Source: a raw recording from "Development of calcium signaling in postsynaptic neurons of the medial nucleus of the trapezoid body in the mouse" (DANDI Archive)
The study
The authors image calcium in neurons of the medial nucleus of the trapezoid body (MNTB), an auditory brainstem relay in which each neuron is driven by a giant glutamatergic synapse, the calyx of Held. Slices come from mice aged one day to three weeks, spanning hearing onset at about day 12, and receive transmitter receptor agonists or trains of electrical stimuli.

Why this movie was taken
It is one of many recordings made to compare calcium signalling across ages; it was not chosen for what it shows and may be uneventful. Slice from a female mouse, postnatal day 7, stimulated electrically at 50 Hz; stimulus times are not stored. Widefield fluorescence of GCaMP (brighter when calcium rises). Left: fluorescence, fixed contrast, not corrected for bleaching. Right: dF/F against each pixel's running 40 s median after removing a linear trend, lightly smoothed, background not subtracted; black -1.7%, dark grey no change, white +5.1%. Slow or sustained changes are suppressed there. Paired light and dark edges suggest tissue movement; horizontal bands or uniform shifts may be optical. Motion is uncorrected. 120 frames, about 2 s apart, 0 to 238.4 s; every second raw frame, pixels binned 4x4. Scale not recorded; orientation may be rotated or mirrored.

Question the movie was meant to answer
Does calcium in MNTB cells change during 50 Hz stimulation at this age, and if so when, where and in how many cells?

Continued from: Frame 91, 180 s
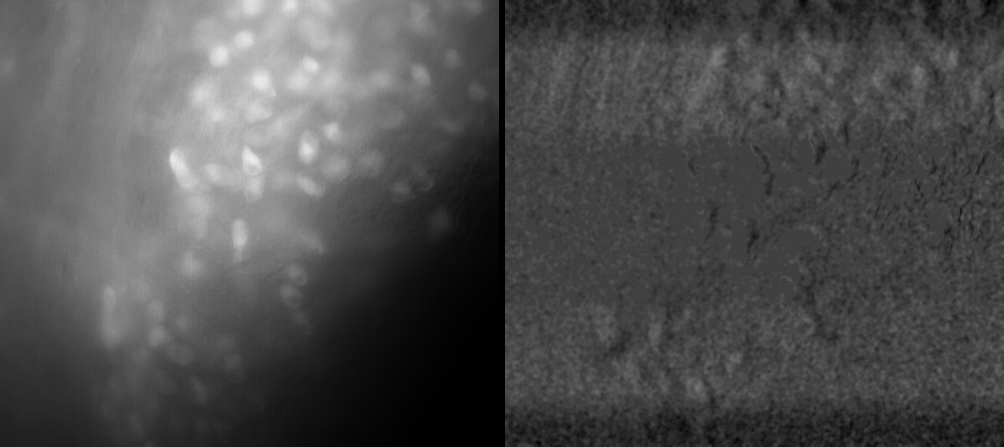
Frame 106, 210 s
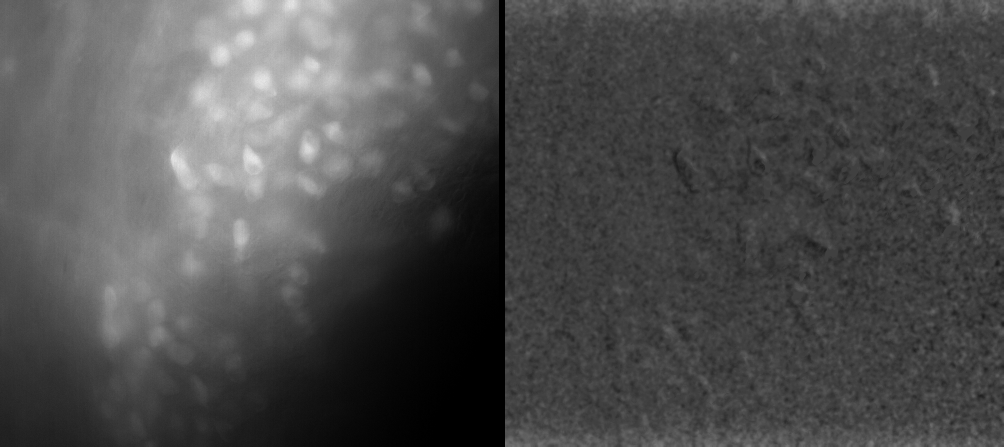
Two more sources in the MNTB begin slow, lasting rises while the earlier ones hold. From about 188 s the site that flashed at 96 s brightens again and settles near 1% above its surroundings by 200 s. A soft source beyond the central group, toward the weakly labelled side, gains about 1.5% by 208 s. The upper soma and the source below and beside it keep their raised signals. Onsets scattered over minutes argue against one synchronous train response and fit independent calcium loading, though the slice's displacement makes focus a possible contributor.

The soft patches on the uppermost cells were gone by 184 s, when the light band had cleared, as expected of an optical or focus effect.

The slice kept drifting away from the fibres until about 202 s. By 200 s the elongated neurons and many neighbours are dark on the side facing the fibre-rich tissue and light on the other. At 204 s the edges turn, and by 210 s they have weakened.

An isolated dim neuron at the nucleus margin carries a compact light spot at 210 s on the same side as the other light flanks, so displacement is likelier than calcium entry. Strong dark bands hid the outer cells at 196 s.

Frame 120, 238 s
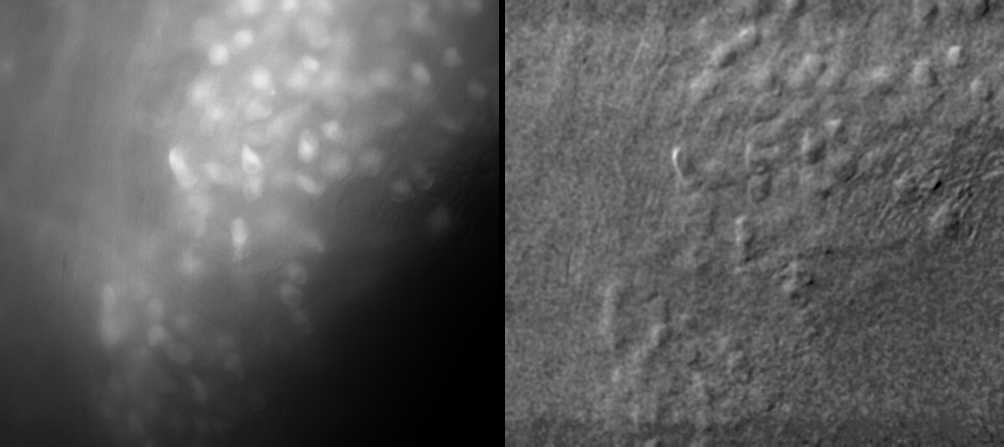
The MNTB neurons end the recording with several cells lastingly brighter than their surroundings, but without a population response to a train. The upper soma that rose after 120 s is still about 5% up, the source between the upper and central groups more than 3%, and those that rose after 188 s remain raised by 1 to 2%. Sustained calcium in these cells is plausible, and none shows the decay expected once an evoked response ends.

The slice also makes one of its largest shifts. Faint edges at 220 s strengthen through 228 to 234 s and ease slightly by 238 s. Most somata are light on the flank facing the fibre-rich tissue and dark on the opposite one, and fibres beside the nucleus show the same relief, so the tissue has moved that way. Cells and nearly unlabelled tissue also lighten together until 234 s, which is not cell-specific. Filled-looking upper somata and the isolated marginal neuron are ambiguous, because dark edges beside several favour displacement or refocusing.

Across the recording, the brief rises at 96 and 122 s and the staggered slow ones are the cell-sized signals. None is proven to be evoked, and synaptic failure is not shown.

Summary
MNTB principal neurons are driven mainly by single calyces of Held. During an effective 50 Hz train, spikes and NMDA receptors should admit calcium, brightening somata across the nucleus until pumps, exchangers and mitochondria clear it. Here no such population rise and decay appears. Instead, scattered cells brighten one at a time.

Two signals were brief: a soft source in the lower group at 94 to 98 s, and one among the upper somata that jumped at 120 to 122 s and halved by 128 s. Many others were slow, each gaining about 1 to 5% over its surroundings in 20 to 40 s and usually staying raised for a minute or more. Central cells rose between 20 and 85 s, including the elongated neuron. An upper soma rose from 120 to 150 s and kept its 5% gain to the end; others followed from 145 and 188 s. Running-median dF/F hid most of these.

Paired edges around 32, 72, 152 to 158, 172 to 178, 200 to 204 and 220 to 238 s were mechanical. Field-wide dimming from 158 s and partial recovery after 222 s affected fibres as much as cells.

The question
Calcium probably does change at this age in this slice, but not as a clear response to 50 Hz stimulation. About a dozen cell-sized sources brighten at different times, so no number of evoked cells can be given. Stimulus times are not stored. In two companion day-7 recordings, one at 50 Hz and one at 100 Hz, brightness jumps across the nucleus at a point equivalent to about 121 s here, if the protocol was the same. The upper source that jumps at 120 to 122 s is therefore the best candidate for a driven cell. The upper soma that begins its lasting rise then is a second, weaker one; some of its neighbours started earlier. The central neurons show no matching jump.

Sampling is 2 s, background dilutes dF/F, and optical bands hide outer cells at times. Failed axon recruitment, weak responses and masking remain possible; synaptic failure at day 7 is not shown.

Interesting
1. The upper cluster at 120 to 124 s combines an abrupt onset in one source with slower rises in its neighbours. A small recruited axon bundle could produce the abrupt part. Confidence that it is real is high, that it is evoked low. Repeated trains with logged times and glutamate receptor blockers would test this.

2. The slow rises are staggered and long-lasting, unlike the cochlea-driven bursts, up to several seconds long, that MNTB neurons fire in living mice before hearing [PMC8871368]. Similar scattered changes occur in companion slices, so they may reflect the preparation. In neonatal cortical slices, injured neurons hold high calcium and do not join evoked activity [PMC11232372], so calcium overload is a reasonable guess. Confidence in the rises is high, in their cause low; focus drift may add to some. A viability dye, focus tracking and calpain inhibition would help.

3. Some somata have dim centres while others look filled. This may reflect focal depth or expression, but GCaMP entering the nucleus also gives injured neurons a filled look [PMC11232372]. Confidence in the difference is moderate, in its cause low. Confocal stacks with nuclear and viability dyes, then agonist responses from the same cells, would distinguish these.

